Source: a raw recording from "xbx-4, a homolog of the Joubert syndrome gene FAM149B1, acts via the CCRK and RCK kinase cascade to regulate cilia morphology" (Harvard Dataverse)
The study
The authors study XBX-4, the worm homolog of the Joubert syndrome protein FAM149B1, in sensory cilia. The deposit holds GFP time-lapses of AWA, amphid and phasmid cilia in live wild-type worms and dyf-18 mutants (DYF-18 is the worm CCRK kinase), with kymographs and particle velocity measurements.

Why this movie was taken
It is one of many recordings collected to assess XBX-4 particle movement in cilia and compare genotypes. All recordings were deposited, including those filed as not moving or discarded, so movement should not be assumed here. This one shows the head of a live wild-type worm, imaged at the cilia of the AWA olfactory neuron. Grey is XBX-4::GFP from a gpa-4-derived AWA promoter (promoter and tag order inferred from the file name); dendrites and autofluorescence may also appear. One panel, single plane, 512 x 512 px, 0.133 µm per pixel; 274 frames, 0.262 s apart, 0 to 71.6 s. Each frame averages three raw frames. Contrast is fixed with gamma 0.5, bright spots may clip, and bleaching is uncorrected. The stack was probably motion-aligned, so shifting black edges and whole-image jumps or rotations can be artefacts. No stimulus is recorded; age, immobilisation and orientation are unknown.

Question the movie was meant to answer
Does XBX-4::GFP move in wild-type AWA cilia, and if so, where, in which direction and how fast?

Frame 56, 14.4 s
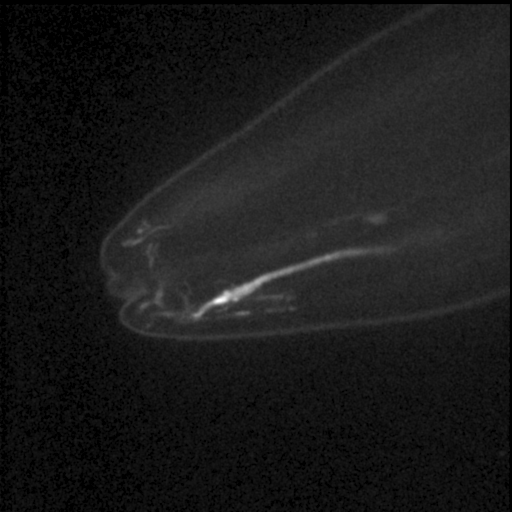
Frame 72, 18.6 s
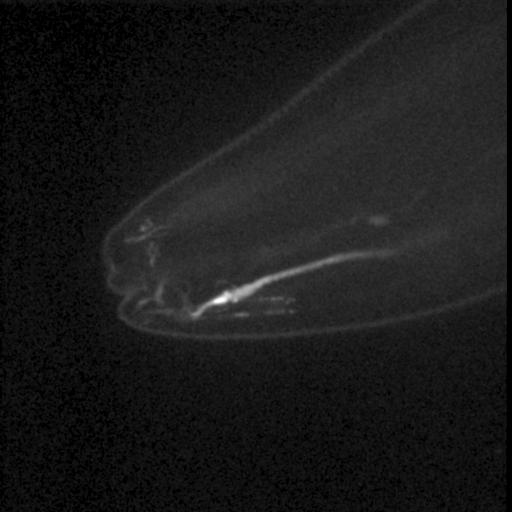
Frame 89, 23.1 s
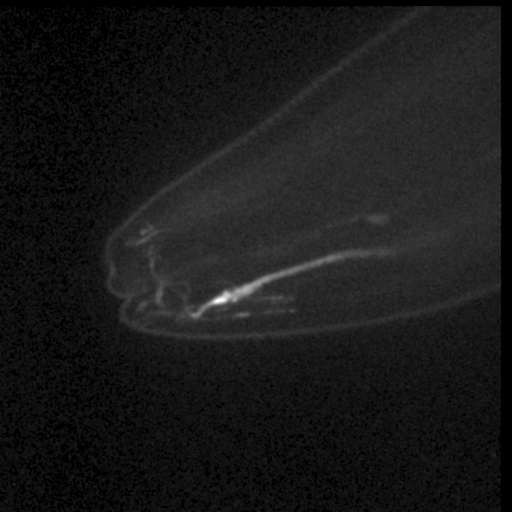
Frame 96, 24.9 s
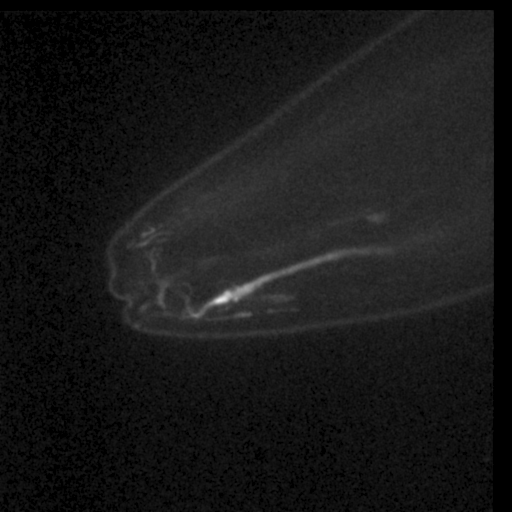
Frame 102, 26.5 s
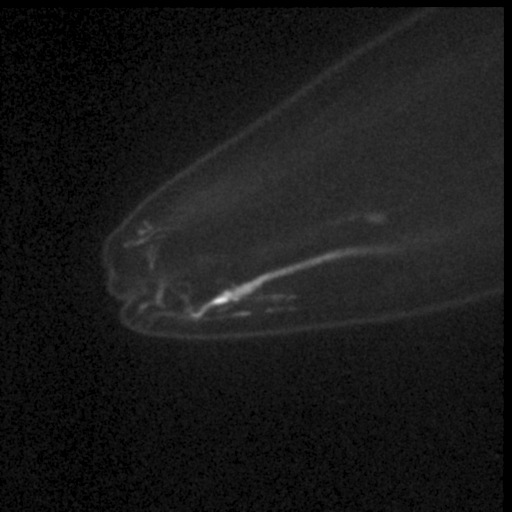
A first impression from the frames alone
Faint XBX-4 pulses run outward along the AWA stalk at about 0.6 µm/s. Seen in the full-rate movie, per the notes: stretches only about 3 to 6% brighter than their surroundings leave the basal peak at about 13, 18, 41.5, 49, 52.5 and 55 s. They move nose-ward at roughly 0.5 to 0.9 µm/s, and continue through the focus step near 43 s. The sparse contact sheets cannot show them. Established: kinesin-II moves at about 0.5 µm/s in other amphid cilia, and trains reach 0.7 to 1.3 µm/s farther out. Inference: XBX-4 rides anterograde IFT trains at a kinesin-II-like pace in this short stalk. The notes report a weaker bias at 0.3 to 0.4 µm/s in a second wild-type recording and none in a third, so the speed is not yet general.

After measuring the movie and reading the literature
Tagged ciliary protein drifts outward along AWA stalk
In one living worm's AWA smell neuron, and more faintly in two of three other normal worms, dim brightness changes of the tagged cilium protein XBX-4 tend to travel from the cilium's base toward the nose at about half a micrometre per second, as ordinary ciliary transport would carry them.

What is untested comes first. No second-colour IFT marker, membrane control or motor mutant exists in this deposit, so the cause of the movement, and the motor behind it, cannot be established here.

What is seen is an outward bias. In this one AWA stalk, brightness correlates better with later brightness nearer the nose than the reverse in 17 of 18 time blocks (p = 0.0004), or 14 of 18 on a shorter path (p = 0.001). It survives a fixed wide window and omission of my registration, and has the same sign on both sides of the focus step. Symmetric frame averaging and smoothing should not create a direction. Alignment and focus changes might, so I simulated a static stalk with the movie's own shifts, slow focus changes and noise: none of 6 runs gave a significant bias.

Several measurements weaken the case. Without tilt correction the stalk is not significant (p = 0.09) and part of the dendrite looks biased outward (p = 0.01), which tilt correction abolishes. The stillest half gives 6 of 9 blocks on one path (p = 0.10) and 9 of 9 on the other. One cuticle line has a small bias. Injected pulses of 3-6% are missed, so individual pulses are marginal: five of the six named times coincide with strong outward passages, 55 s does not, and 16 of 38 outward peaks spread over 3-66 s are as strong.

Speed is 0.41-0.44 um/s by lag, 0.65 without tilt correction, near but slightly below the stated 0.6.

Of five other movies, one dyf-18 animal shows unmistakable base-to-tip tracks at 0.35-0.39 um/s, which validates the method. Two of three further wild types show weak bias, one none, and the second mutant movie is unusable.

The likeliest cause is anterograde IFT carrying XBX-4: OSM-6 is reported to move in this compartment and rarely in the branches. Diffusion from the basal pool can mimic the lags, but in simulation it fades by mid-stalk, which the observed fluctuations do not; it is not excluded. Kinesin-II cannot be named from the pace, since motors start slowly near the base of worm cilia.

Novelty is low. The deposit states that XBX-4::GFP movement in AWA was kymographed and its velocities measured in both genotypes. The paper could not be opened, so its reported speed and the fate of this recording are unknown. The observation is real, faint and the object of the source study.

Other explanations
(1) Diffusive or membrane spread from the bright basal pool (about 12%). For: simulated diffusion at 0.3 um2/s gives outward lags of 0.5-2.4 s over 0.4-1.3 um, not far from the observed 1.0-3.2 s, so lag alone does not exclude it. Against: simulated fluctuation falls to about 20% of its source value by mid-stalk, whereas the observed cleaned rms does not fall (0.041 near the base, 0.030-0.033 farther out), though that rms includes noise and tilt. The dyf-18 tracks are straight. Not excluded.
(2) Tilt, focus or sliding read as motion (about 7%). For: the bias needs tilt removal to be significant, gain-only dendrite is also biased, and the stillest half is weaker on one path. Against: static-stalk simulation 0/6; sign does not follow the direction of sample motion (7/9 and 8/9 blocks outward).
(3) Fixed illumination or camera pattern under an aligned sample (about 2%). Against: should reverse with sample motion; it does not.
(4) Chance (about 1%): p = 0.0004-0.005, with several path choices tried.
Processing: averaging three frames and 0.8 px smoothing are symmetric in direction, so could blur but not create an outward bias (inference). Alignment could; with the actual shifts applied to a static stalk it did not (0/6). Single-plane imaging leaves out-of-plane tilt as the residual risk.

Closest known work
Nearest paper opened: PMC11593760 (passages): OSM-6::split-GFP moves in the AWA primary stalk, very rarely in thin branches; all IFT abolished in kap-1; osm-3(ts) after upshift; S2 Table tabulates anterograde movement in the AWA stalk (not readable). Same compartment and direction; different protein. What is left beyond it is only that XBX-4 shows the same bias, and the source deposit already claims XBX-4 movement.
PMC8692433 (source; tried, not openable): same reporter, cell and genotypes; deposit says AWA movement and velocities were quantified.
PMC11043347 (opened, passages): kinesin-II near the ciliary base about 0.1 to 0.35 um/s, then faster; other cells, other proteins.
PMC9391949 (opened): XBX-4 upstream of DYF-18; AWA cilia; no XBX-4 transport.
PMC13126320 (opened, main text): xbx-4 behaviour; the part read reports no transport.
PMC10281263 (opened, passages): interview citing the source.
PMC3555793 (search abstract only): DYF-5 regulates cilium length and IFT.

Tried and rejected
Gain-only normalisation: stalk not significant, proximal dendrite falsely biased. Speed fit allowing negative lags: unstable (0.76, CI -9 to 14; also meaningless for WT 067 and 079), replaced by a positive-lag fit that assumes outward travel. First registration failed on a library argument. Diffusion simulation at 3 um2/s did not run stably and is not used. Retrograde transport: no overall inward excess, though brief inward peaks exist. Motor identification from speed: rejected. Pulse at 55 s: not supported. dyf-18_017 and _040 not opened (limit of five).

